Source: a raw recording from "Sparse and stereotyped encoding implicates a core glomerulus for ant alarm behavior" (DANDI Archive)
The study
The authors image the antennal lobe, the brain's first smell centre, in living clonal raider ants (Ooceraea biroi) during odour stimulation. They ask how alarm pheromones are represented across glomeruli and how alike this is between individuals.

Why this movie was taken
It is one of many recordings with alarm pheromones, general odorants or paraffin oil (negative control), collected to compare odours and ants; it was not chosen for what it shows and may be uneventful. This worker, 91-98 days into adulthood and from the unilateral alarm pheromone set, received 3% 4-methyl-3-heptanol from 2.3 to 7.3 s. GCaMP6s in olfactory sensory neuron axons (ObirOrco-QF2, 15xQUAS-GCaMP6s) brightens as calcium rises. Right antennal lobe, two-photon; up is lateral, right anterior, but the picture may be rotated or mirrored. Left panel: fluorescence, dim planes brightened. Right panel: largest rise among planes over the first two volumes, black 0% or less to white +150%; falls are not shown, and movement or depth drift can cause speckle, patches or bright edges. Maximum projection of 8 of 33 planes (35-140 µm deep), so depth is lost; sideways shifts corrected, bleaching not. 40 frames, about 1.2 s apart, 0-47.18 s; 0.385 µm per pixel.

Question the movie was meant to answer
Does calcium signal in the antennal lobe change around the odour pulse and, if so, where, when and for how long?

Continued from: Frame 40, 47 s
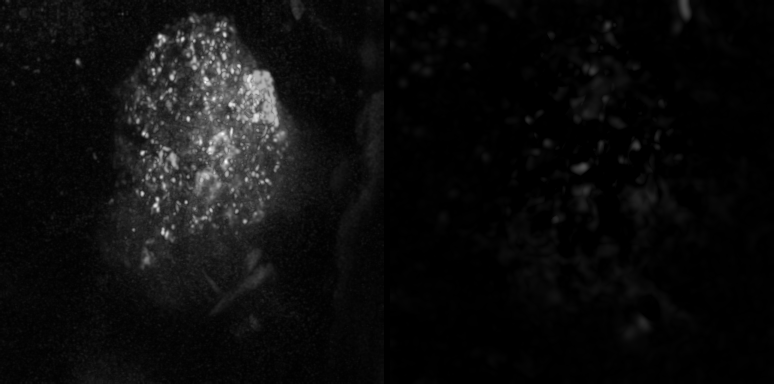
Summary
Olfactory sensory neurons send axons from the antenna into glomeruli of the antennal lobe. Odour-opened receptor-Orco channels should make them spike and let calcium into their terminals, which GCaMP6s reports on this input side only. Before the pulse (0 s), the axons already formed bright puncta and two central ring-like glomeruli. During 4-methyl-3-heptanol (2.3-7.3 s), only small rises came and went, mostly with tissue movement. A patch on the lobe's flank, about 4 µm across, then rose at 7-8 s, peaked near 11 s at more than 80% over baseline and declined to almost nothing by 35 s, with dips at 15 and 22 s when the tissue shifted. Throughout, the fold outside the lobe switched between strands and a curved band and the lower-margin cluster often changed with it, but fold and lobe moved partly independently. The central rings dimmed from about 7 s, most abruptly at 12-13 s, and never recovered.

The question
Signal probably did change with the odour, in one small place: a few flank terminals, from 7-8 s to roughly 34 s. The late start matches other recordings. In this ant's 4-methyl-3-hexanol trial a whole glomerulus began to rise at about 7 s, peaked near 10 s and faded over some 20 s. The flank site also rose, at 7-8 s, in a second 4-methyl-3-heptanol trial from this ant, but hardly (under about 15%) with 4-methyl-3-hexanol. Sparse responses to this alcohol are known in clonal raider ants [PMC11265976]. The patch is smaller than a glomerulus and no paraffin oil trial was compared, so displacement is not fully excluded. The lower-margin cluster (6 s) and upper-lobe spot (7 s) recurred long after offset with movement, so they are poor candidates. The glomerulus that rose with 4-methyl-3-hexanol stayed flat here. Weak or inhibitory changes, and responses in the 25 planes not shown, remain untested.

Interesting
1. The central rings fell to about two thirds of their starting brightness by 13 s, while the patch on the lobe's edge lost only some 5%. In two other trials of this ant the fall by then was about 10% or less. Resting calcium may drop, perhaps by presynaptic inhibition, but the abrupt step during a shift makes depth displacement at least as likely. Confidence is low. A calcium-insensitive red marker in the same axons, with paraffin oil trials, would separate these.

2. The fold revisits a few positions, with irregular switches. Muscle or gut contractions could drive this. I am fairly confident of movement, but not of its source. Filming the mouthparts and antennae, or tracking depth against a static marker before and after blocking muscle, would test it.

3. The flank response is tiny and outlasts the pulse by more than 20 s. Lingering odour, slow calcium clearance or continued firing could prolong it. Confidence that it is odour-driven is moderate. All 33 planes with three-dimensional registration, over repeated odour and paraffin oil trials, would show whether it is the edge of a glomerulus. By contrast, the upper-lobe patch (33-45 s) and the spot between the rings (38-47 s) arose too late to be tied to the odour.

